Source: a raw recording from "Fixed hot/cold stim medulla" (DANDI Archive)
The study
Live larval zebrafish are imaged while the water flowing past them is warmed and cooled, to ask how medulla neurons represent hot and cold. Optical planes are recorded one after another, each in its own run of the same temperature sequence.

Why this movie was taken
It is one plane (index 5) of fish 95 (6 days old, nac -/-; Elavl3-H2B:GCaMP6s), one recording of many, not chosen for its content. It is aimed at the medulla, but the field can include neighbouring regions. GCaMP6s sits in neuronal nuclei: each small spot is a nucleus, brighter when its neuron is active. One grey panel, 171 frames, each a 6.3 s average of 15 raw frames, 0-1068 s; 0.893 µm per pixel. Approximate stimulus: start 24.7 °C; cooling 27-78 s to 18.6; stepwise warming 78-226 s to 33.9, with small dips; near 32.2 until 319 s; cooling to 18.6 by 415 s; warming 500-547 s to 25.0 and 629-659 s to 32.4; cooling 732-811 s to 25.5 and 868-924 s to 18.5; warming 972-1011 s to 28.6; 25.2 at 1052 s; 29.3 at the end. Averaging hides fast events; speckle is photon noise; contrast is fixed; motion, focal drift and bleaching are uncorrected.

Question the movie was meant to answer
Does fluorescence of nuclei in this plane change with water temperature, and if so where, when and in which direction?

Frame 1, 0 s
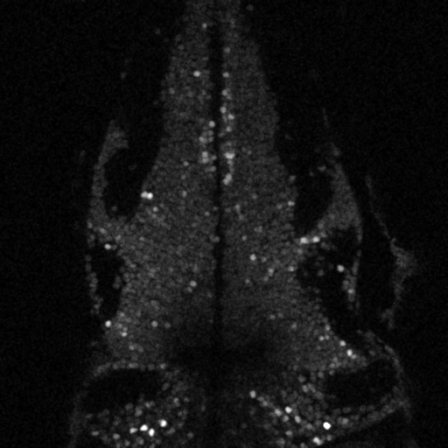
This is the hindbrain of a living six-day-old zebrafish. The left and right medulla flank the dark midline and taper toward what is probably the spinal cord, while the broad end leads to more rostral tissue, perhaps cerebellum or midbrain. Dark pockets beside the medulla probably include neuropil and ear spaces, which hold few labelled nuclei.

Firing opens voltage-gated calcium channels, and calcium reaching the nucleus brightens H2B-GCaMP6s. The nuclear signal is slow, so each 6.3 s average reports sustained activity, and silencing shows only as dimming of an already bright nucleus. From other work, trigeminal and other somatosensory neurons carry skin temperature into the hindbrain, where circuits can encode warmth, cold or their rate of change and drive swimming. Warming and cooling the water will test which neurons follow which feature.

At 24.7 °C, before any change, most medullary nuclei are uniformly dim. A minority are bright: paired clusters along both sides of the midline in the caudal medulla, scattered lateral cells, and groups in the rostral tissue on both sides. These neurons are probably tonically active, although strong expression would look the same in one frame. No temperature response can be judged yet; this is the baseline.

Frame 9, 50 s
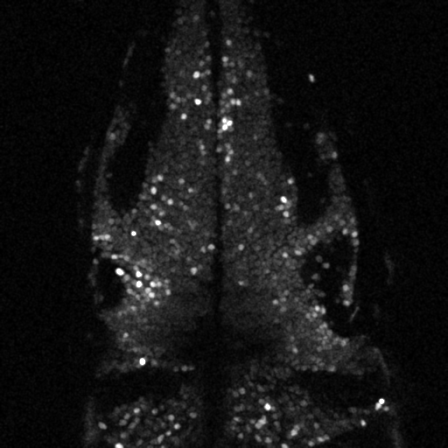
Cooling is now recruiting a group of neurons in the lateral, more rostral hindbrain, beside the dark pocket on one side. Their nuclei are dim at 25 s, begin to brighten around 31 s and are among the brightest in the medulla by 50 s, roughly 22 °C. Because neighbouring nuclei hold their places from 31 to 50 s, this is probably a real calcium rise. The opposite lateral margin brightens more weakly, so the drive may be one-sided, or a tilted plane may cut the matching group poorly.

A few midline neurons in the caudal medulla also brighten, while most nuclei stay dim, so the response is selective. These cells may receive cold-driven sensory input, but they could instead follow falling temperature, arousal or swimming; the later cold steps will help separate these.

Focal drift brought different cells into view during the first 19 s, so 25 s is a better baseline than 0 s. The column of lateral cells farther caudal appeared before cooling and is not clearly a cold response.

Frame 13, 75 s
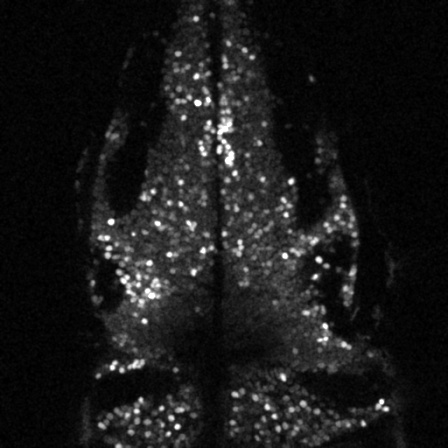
Deepening cold is now drawing in many more neurons, on both sides and along the length of the medulla. The early lateral group gains members steadily, from a handful of bright nuclei at 50 s to a crowded cluster by 69 s, as the water nears 19 °C. Paired midline neurons in the caudal medulla follow more slowly: they strengthen from about 63 s and form bright strips beside the midline by 75 s, stronger on one side. The lateral-first order could mean that sensory input arrives there and then spreads to midline circuits, perhaps premotor ones, but different cold thresholds or slow nuclear calcium would look similar.

At 75 s scattered nuclei across the medulla, the opposite lateral margin and the rostral tissue brighten together. Some is probably widespread activity linked to arousal or swimming, but a few lateral cells appear or fade abruptly, so a focal shift contributes. The gradual rises through 69 s, with neighbours in place, are the firmer cold responses. Absolute cold and cooling rate remain inseparable.

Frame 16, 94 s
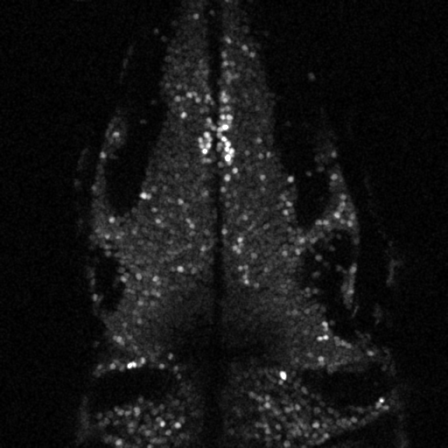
As the water stops cooling and begins to warm, the recruited neurons fall quiet, but not together. The early lateral group fades first: its crowded nuclei are about a quarter dimmer by 82 s and close to their starting level by 94 s. Scattered neurons across the medulla and much of the rostral tissue dim more gradually. Many medullary landmarks hold position, so most of this is falling calcium, although a small focal change may contribute.

At 82 s the water is only about 19.5 °C, colder than the 22-24 °C at which the lateral group was first recruited, yet the group is already losing activity. It therefore follows the direction of change, or adapts, more than absolute cold; inhibition triggered by warming could also explain it. By 94 s, near 22.5 °C, slow nuclear calcium may still be clearing.

The paired midline neurons in the caudal medulla stay bright on both sides, dropping only about a fifth by 94 s. They may encode cold itself or hold a persistent state; slow calcium clearance alone is less likely, given how quickly the lateral nuclei dimmed.

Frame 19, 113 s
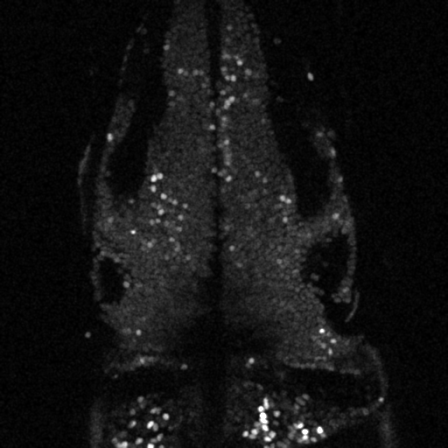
The caudal midline neurons are now losing their cold drive as the water completes its return to 25 °C, where warming ends at about 105 s. By 101 s their signal has fallen nearly to its level at 25 s, in a view at almost the same depth. Their cold response was real: from 82 to 94 s they were about twice as bright as in the matching view at 6 s, and they outlast the lateral rostral group. That fits a signal of cold itself, or a slower adaptation, better than a signal of falling temperature alone.

After 101 s the plane moves quickly through depth, as the ear spaces, skin and rostral margin change outline. The midline clusters become a few hazy nuclei, and a lateral medullary group beside the dark pocket becomes prominent by 113 s. Both changes coincide with this shift, so they cannot be read as silencing or as warm recruitment, especially since the water is only back at its starting temperature.

The rostral tissue brightens sharply by 107 s, most on one side. It may follow rapid warming, relief from cold or arousal, although the new depth contributes.

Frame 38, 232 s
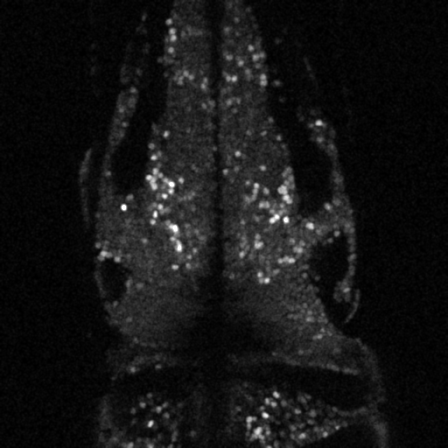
Warming past about 30 °C abruptly recruits lateral medullary neurons on both sides. At 157 s, near 29 °C, only modest groups are bright beside the lateral pockets. At 163 s, as the water peaks near 30.3 °C, nuclei across both lateral medullae roughly double in brightness within one average, with tissue outlines unchanged, so this is a real calcium rise. Slight smearing along the body axis at 163-170 s suggests that the tissue moved, so a swim or struggle may have added to a heat response; larval zebrafish have neurons that combine thermal and motor signals (PMC12151342).

Part of this activity fades as the water dips to 28.7 °C by 195 s. By 214 s, near 33 °C, dense clusters extend rostrally and inward, and they stay bright at 232 s. Many cells recruited at 163 s are as bright again at 207-219 s in a similar plane, which favours heat drive, perhaps trigeminal, over movement alone for this core.

The caudal midline column on one side takes the opposite course. It is strong at 125-144 s and about half as bright from 170 s onward in matching views, so heat probably suppresses it. The plane changes repeatedly, so the number of recruited cells remains uncertain.

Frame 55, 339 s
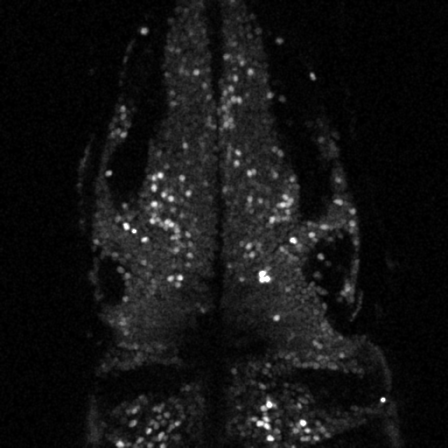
The lateral medullary neurons keep firing through the warm hold with little sign of adaptation. Their modest dimming around 245 s recovers by 257 s as the plane returns to its earlier depth, so it does not show a fading response. From 270 to 320 s, near 32 °C, the clusters on both sides stay more than twice as bright as in matching views at 113 and 157 s. This fits a sustained warm signal better than tonic firing or a response to warming itself.

Between 251 and 270 s the tissue shifts in depth: cells appear in the ear space and skin, and the caudal midline column returns. The intense trio of nuclei in the rostral hindbrain is not just a product of that shift, because it was dark in matching views at 113 and 157 s. It was partly bright at 213-258 s and is intense from 270 s, so these neurons probably build up a slow, sustained warm signal.

Cooling has run for about 20 s by 339 s. The lateral clusters dim only slightly near 29.4 °C, a temperature at which they were still quiet during warming at 157 s. Persistent firing, or tissue lagging behind the water, could explain this. A small pair opposite the trio also brightens between 320 and 339 s, but a small depth change may contribute.

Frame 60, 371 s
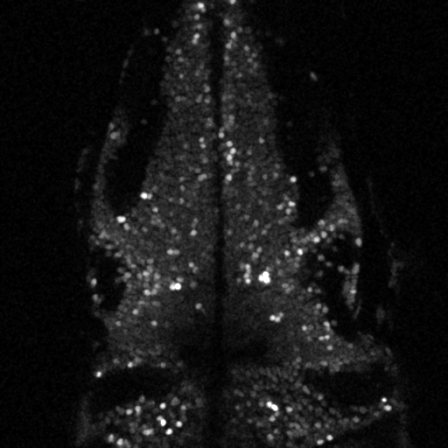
The heat-activated lateral medullary neurons lose drive only slowly as the water cools to about 25 °C by 371 s. On one side, a curved row of nuclei dims step by step from 339 to 352 s while still recognisable in place, and the opposite group dims about as gently. At 352 s, near 27.5 °C, both sides remain roughly twice as bright as in matching views at 25 °C early in the movie. Activity that began abruptly near 30 °C during warming thus persists well below that temperature during cooling, through slow network decay, tissue lagging the water, or rebound as heat is withdrawn.

The rostral trio stays intense through 371 s. The pair opposite it is bright at 346-352 s although dark at this depth at 25 and 101 s, so it is genuinely active, either from the preceding heat or from cooling. Its rearrangement as the plane moves makes its onset uncertain.

From 358 s the ear spaces and brain margin change, and different nuclei appear in the rostral hindbrain and caudal tip. Caudal midline neurons at 364-371 s are no brighter than in the matching view at 6 s, so cooling is not yet clearly engaging them. No crowded cold-type lateral group has formed.

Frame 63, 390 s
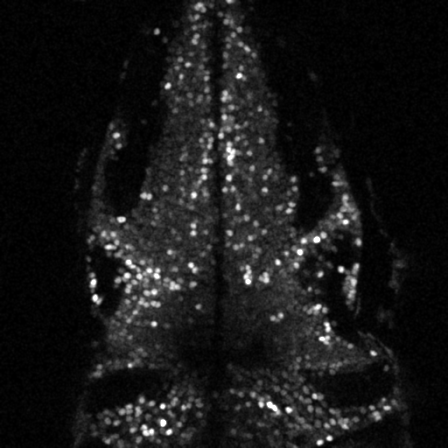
Renewed cooling is now recruiting neurons on both sides. The crowded lateral group beside the dark pocket in the rostral hindbrain returns on one side: its nuclei are faint at 371 s and brighten step by step to 390 s, while many neighbours hold their places. The opposite margin brightens more sparsely. Midline strips in the caudal medulla strengthen on both sides over the same period, from a level at 371 s that was no higher than before any cooling.

The water had been falling from 32 °C for about 50 s before this lateral rise, which spans roughly 25 to 22 °C, near where a similar group joined during the first cooling. At 346-352 s the group was still at its resting level in a plane that would have shown it. Falling temperature alone therefore seems insufficient; these neurons probably need cooling within a cold range.

The rostral trio remains bright at 377 s and then begins to dim, even though the plane is nearly steady by 383-390 s. It outlived the heat by about a minute and is probably losing a slow warm signal or being inhibited by cold. Changes at the skin and rostral margin show that some drift continues, so not every change is calcium.

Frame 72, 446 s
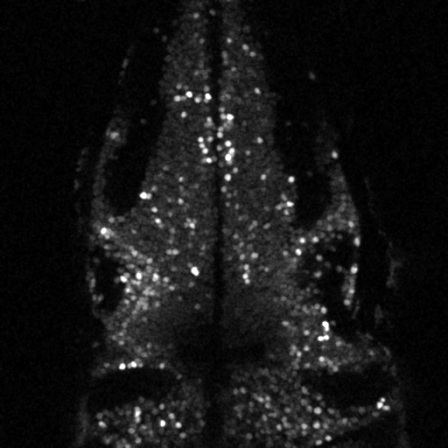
The cooling-recruited neurons fire most widely as the water reaches its coldest, then partly adapt. Activity spreads through both medullary sides and the rostral tissue from 390 to about 415 s, when the lateral clusters and midline strips are crowded with bright nuclei. From 427 to 446 s the lateral group weakens by about a third and scattered medullary nuclei dim, although landmarks such as a row of nuclei beside the opposite dark pocket stay in place. The lateral nuclei nevertheless remain about twice as bright as in matching views before cooling, so they are not silenced.

Cooling ended at 415 s and the water stays near 18.6 °C, so this decline does not need warming. These neurons probably respond most strongly to falling temperature within a cold range and then settle to a weaker cold signal.

Clusters flanking the caudal midline stay bright, as after the first cooling, and a short transverse row beside them strengthens from 402 to 427 s. They may carry a sustained cold signal.

The rostral trio moves the other way. It fades steadily from 396 to 427 s while the plane is nearly still, so these warm-active neurons are falling silent in the cold. Depth drift resumes by 446 s.

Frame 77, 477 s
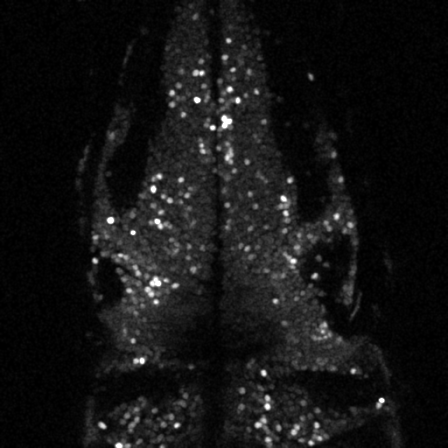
While the water is held cold, the recruited medullary neurons keep a reduced but raised level of activity, and no new broad recruitment appears. From about 465 to 477 s the plane is steady and matches the view at 25 s, before any cooling. In that comparison the lateral rostral group is still more than twice as bright, scattered medullary cells about one and a half times, and the caudal midline clusters about a third brighter. This is therefore more than tonic firing: constant cold continues to drive these neurons, most strongly the lateral group, at a lower level than during cooling. The haze around the small bright knot within the lateral group thins further, which fits continued adaptation or slow calcium clearance.

Most of the change before 465 s is probably depth movement rather than firing. The paired midline clusters fade while different nuclei appear beside and caudal to them, as the skin, ear spaces and rostral tissue change too. Because this happens during the hold, the preparation may be settling slowly after the temperature change.

The transverse row that had strengthened near the end of cooling leaves the plane in this way, so whether it kept firing cannot be judged.

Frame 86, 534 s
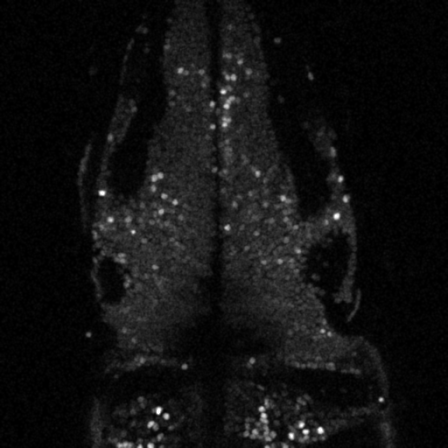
The last cold-driven activity now drains away, partly before and partly during early warming. Through the end of the hold the lateral rostral group keeps adapting: its bright knot dims from about 484 s while a few neighbours flare briefly, and the group is near two thirds of its 477 s level by 503 s. By 515 s, with the water near 20.4 °C, that group and scattered medullary nuclei are clearly dimmer, although the surrounding landmarks still match. This suggests loss of residual cold drive or inhibition triggered by warming on top of continued adaptation.

The caudal midline clusters hold steady until warming begins and then fall, reaching by 515 s about the level they had at 25 s. Cells still bright there, and several lateral cells, are therefore probably tonically active, while the extra cold-driven part of the midline signal is gone. Rostral tissue brightens only slightly, much less than during the first warming.

By 528 and especially 534 s, the midline clusters, skin and ear spaces change together, so drift probably explains much of the later dimming. No dense heat-type lateral recruitment appears near 23 °C.

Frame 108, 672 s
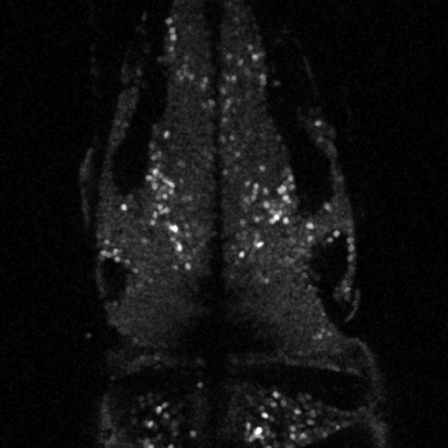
Renewed warming recruits the lateral medulla on both sides, again abruptly and near 30 °C. During the hold near 25 °C no dense group forms; although the plane wanders, the 534 and 628 s views match closely, and the same lateral trio and midline column stay bright, so these neurons are probably tonically active. Warming through 28 °C at 641 s changes little, and at 647 s, near 29.5 °C, only a faint curved string appears on one side beside that still-recognisable trio. At 653 s, near 31 °C, the string is about twice as bright, as in the jump at 163 s.

By 672 s, just after warming ends near 32 °C, dense bright clusters occupy both lateral medullae, far brighter than in the matching plane at 540-590 s. Because warming from 18.6 to 25 °C recruited no such clusters, rising temperature alone seems insufficient; these neurons probably need warmth near 30 °C, perhaps through converging trigeminal input, although arousal or swimming could add.

The caudal midline column weakens as this happens and by 659-672 s is less than half as bright as in the matching plane at 590 s. Depth drift is therefore not enough to explain its loss, and heat probably suppresses it.

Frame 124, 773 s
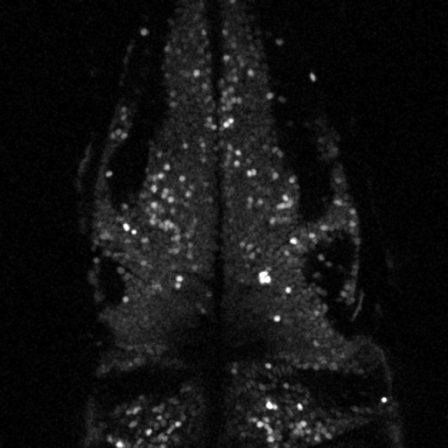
The heat-recruited lateral neurons keep firing through the warm hold and well into the next cooling. On both sides the clusters stay bright and recognisable from 672 to 754 s, more than a minute after warming ended and about 20 s into cooling, with no clear adaptation on either side. This strengthens the case for a sustained warm signal.

By 773 s, near 28.7 °C, the curved string is slightly dimmer but still traceable, much as it dimmed early in the previous cooling from heat. Both clusters remain about twice as bright as in the matching 25 °C view early in the movie, although during warming they were barely active at 29.5 °C. Heat withdrawal is the likeliest cause of the dimming, with persistent firing or tissue lag keeping them active. No dense cooling-type cluster appears, supporting the idea that those neurons need falling temperature within a colder range.

The rostral trio reappears by 691 s and becomes intense by 716 s. It was dark at 628-647 s in a matching plane, so this is mainly a slow rise in firing during the hold, as in the first heat episode, rather than focus. Cells appearing in the ear space and the returning midline column show that depth drift continues.

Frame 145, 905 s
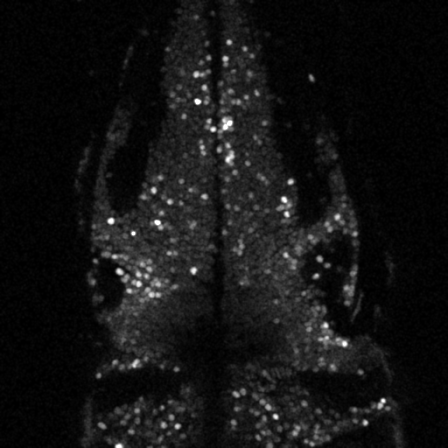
Cooling into the cold range is recruiting hindbrain neurons for a third time. The crowded lateral rostral group beside the dark pocket is only faint through the hold near 25 °C and still weak at 880 s, just after cooling resumes. By 892 s it is rising, and by 905 s, near 20.5 °C, it is packed with bright nuclei, while a smaller group on the opposite rostral margin brightens too. The preceding cooling from 32 to 25.5 °C recruited no comparable cluster, so these neurons probably need falling temperature within a colder range, though arousal could add.

The heat-recruited lateral neurons thin out from 773 to 817 s and most are quiet by 842-861 s. The plane shifts between 792 and 817 s, but matching views at 785 and 867-880 s confirm that they lose about half their signal, as expected when warm drive ends. The rostral trio fades more slowly: it stays bright to about 823 s, then dims to a trace by 861 s while the plane is almost steady near 25 °C, so its warm signal decays over a minute or so.

Caudal midline clusters are visible throughout the hold. They are flat until about 880 s and rise with the lateral group from 886-892 s, so the lateral-first order of the first cooling is less clear here.

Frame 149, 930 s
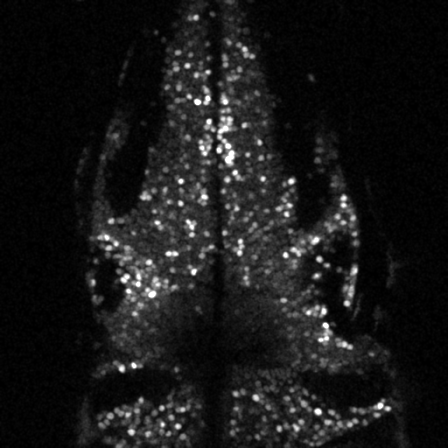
The last part of the cooling is driving a much wider network: at 18.5 °C, neurons along the whole length of both medullae and in the rostral tissue are active together. The lateral rostral group, already crowded at 905 s, gains relatively little until it thickens at 924-930 s. The caudal midline clusters instead fill into paired strips, and scattered medullary neurons join step by step. A small midline-adjacent trio and a nearby pair of nuclei are faint at 905 s and bright by 917 s, with neighbours in place, so these are probably real calcium rises.

This broad recruitment near the coldest point has now followed all three coolings, which makes it hard to blame on drift alone. It probably reflects spread from cold input into premotor circuits, or higher cold thresholds, although arousal or swimming could recruit the same cells. Brightening continues just after cooling ends at 924 s, as slow nuclear calcium would allow. A few lateral nuclei fade or flicker, so some focal movement persists.

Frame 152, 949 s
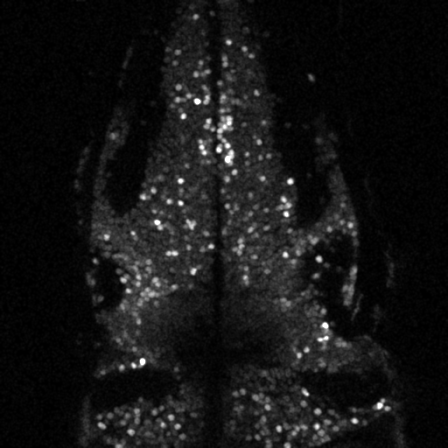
The cooling-recruited network is adapting while the water stays near 18.5 °C, more than 20 s before the next warming. The lateral rostral group beside the dark pocket holds its peak to about 936 s and then dims step by step, losing roughly a third of its brightness by 949 s. Its nuclei remain distinct and about twice as bright as in matching views at 25 °C, so the group is weakened rather than silenced. Many scattered medullary neurons, and the midline-adjacent trio and nearby pair recruited by 917 s, weaken in place too. This repeats the decline after the second cooling, strengthening the view that these neurons respond most to falling temperature within a cold range and then keep a smaller cold signal. Slow calcium clearance probably stretches the decline, so firing may have dropped soon after cooling stopped.

The compact caudal midline clusters lose less, about a fifth, and stay more than twice as bright as in the hold near 25 °C. That favours a sustained cold signal over tonic firing. The opposite rostral margin dims too, but different nuclei appear there by 942 s, so a small depth shift may contribute.

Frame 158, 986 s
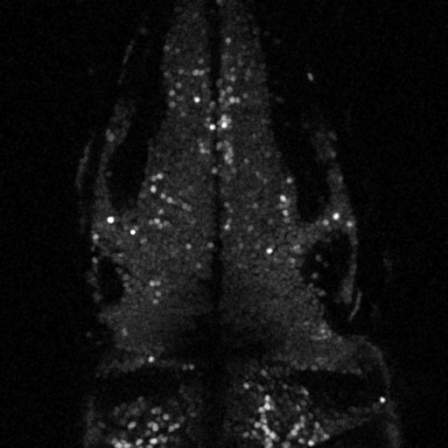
Early warming is silencing the medullary neurons that stayed active in the cold, as it did near 515 s. During the rest of the hold, the packed lateral rostral group thins only slowly, and a small knot within it stays bright to 974 s, just after warming starts. The knot then drops sharply at 980 s, near 19.3 °C, and only a few faint nuclei remain by 986 s, near 21 °C. Scattered medullary neurons dim with it on both sides, fastest from 974 to 986 s. This favours loss of residual cold drive or inhibition triggered by warming over continued adaptation alone.

The caudal midline clusters, steady through the hold, also fall once warming starts, to about the level they had at 25 s: the more rostral pair becomes a haze, while a few cells farther caudal stay bright and are probably tonic. The rostral tissue changes its pattern but is not clearly brighter overall, so it gives no firm sign of relief from cold here.

Nuclei there rearrange and ear-space cells fade, so a small drift probably exaggerates the changes. Isolated lateral nuclei that brighten at 961 s, before warming, and at 980 s share no common timing with temperature.

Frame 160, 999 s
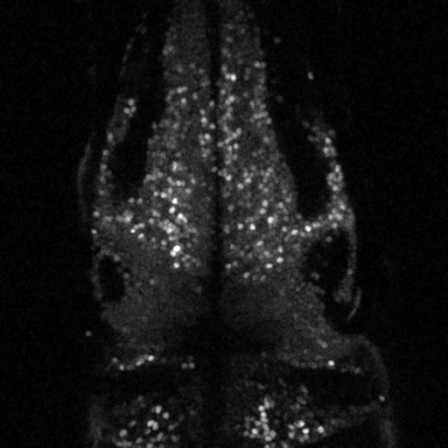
A sudden, bilateral burst of activity sweeps the medulla during the fastest warming of the sequence, about 0.4 °C per second. At 993 s, near 24 °C, many nuclei are stretched along the body axis, which shows that the tissue moved during the average, and widespread faint brightening is already visible. By 999 s, near 26 °C, dense bright nuclei fill both medullae and run caudally beside the midline. A swim or struggle probably accompanies the burst, although no tail recording shows that the fish swam.

The plane has shifted since 986 s, but its outlines now match those at 163, 534 and 647 s. In similar planes the same positions hold only dim nuclei, apart from partial brightening at 163 s; at 999 s they are about three times brighter. Focus therefore cannot explain the burst. Many cells that jumped together at 163 s, also during rapid warming, are bright again, with many more beyond them.

Warming through 25 °C near 547 s recruited nothing comparable, and 26 °C is well below the temperature at which the lateral heat clusters switched on. Rate of warming, premotor drive, arousal or sensory feedback from movement are thus likelier than a pure temperature signal, and larval zebrafish do have neurons that mix thermal and motor signals (PMC12151342). Rostral tissue shows no matching surge.

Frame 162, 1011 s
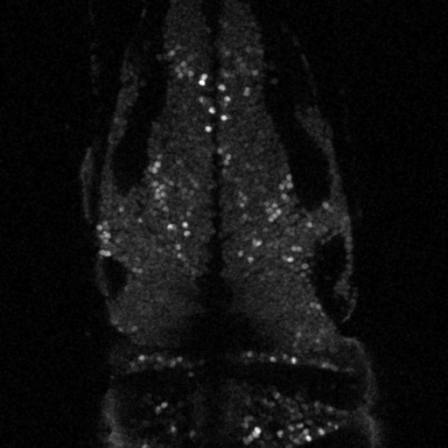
The burst is over within about 12 s. At 1005 s many of the nuclei crowded along both medullae have dropped to a faint level, with small groups still modestly bright on both sides, and by 1011 s only sparse, isolated nuclei are bright beside the caudal midline and in the lateral medulla. Such a brief event, begun with visible movement and ending while the water was still warming toward 28.6 °C, fits a swim, a struggle or a response to the rate of warming better than a signal of temperature itself.

The tissue also moves to another depth over these two averages: the strips beside the ear spaces lose their bright cells, one ear space shrinks and many nuclei are replaced. Individual cells can therefore not be followed out of the burst, and how fast their calcium fell is unknown. Slow nuclear calcium may account for the faint activity at 1005 s.

A caudal midline pair stays bright at 1005 and 1011 s, probably tonic. Small lateral groups now flank both dark pockets as warming ends. They are brighter than the same region during the 25 °C hold near 550-570 s on at least one side, so they may carry a weak warm signal. Rostral dimming is uncertain because of the depth change.

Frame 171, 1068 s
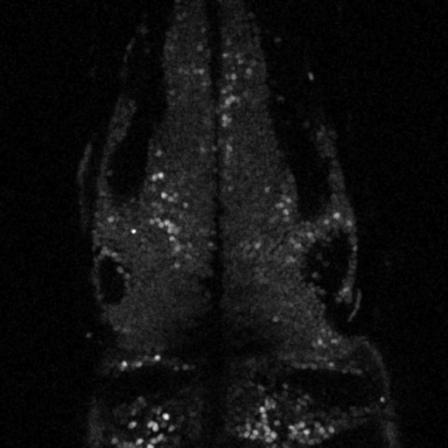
The lateral medullary groups carry at most a weak warm signal through this last swing, down to 25.2 °C by 1052 s and back to about 29 °C. The clusters beside both dark pockets stay recognisable from 1011 to 1030 s; on one side they are roughly one and a half times brighter than in the matching 25 °C plane near 550-580 s, and on the other they barely differ. They soften by 1043 s as the water cools. By 1068 s, with rewarming, a curved string is visible on one side, but it is no brighter than in matching planes near 25 °C and far below its level in the two heat episodes. Full recruitment is therefore absent at 29 °C, as expected if these neurons switch on near 30 °C during warming. The rostral trio also stays dark.

Caudal midline neurons on one side are brighter at 1049 s, at the end of cooling, than in matching views during heat, then dim by 1068 s to about their level in heat. This opposite course fits their cold-linked rises and heat-linked losses. No dense cold-type lateral group forms, as expected if it needs colder water.

Drift limits all this: from 1049 s the ear spaces and skin change outline, and rostral nuclei rearrange as they brighten.

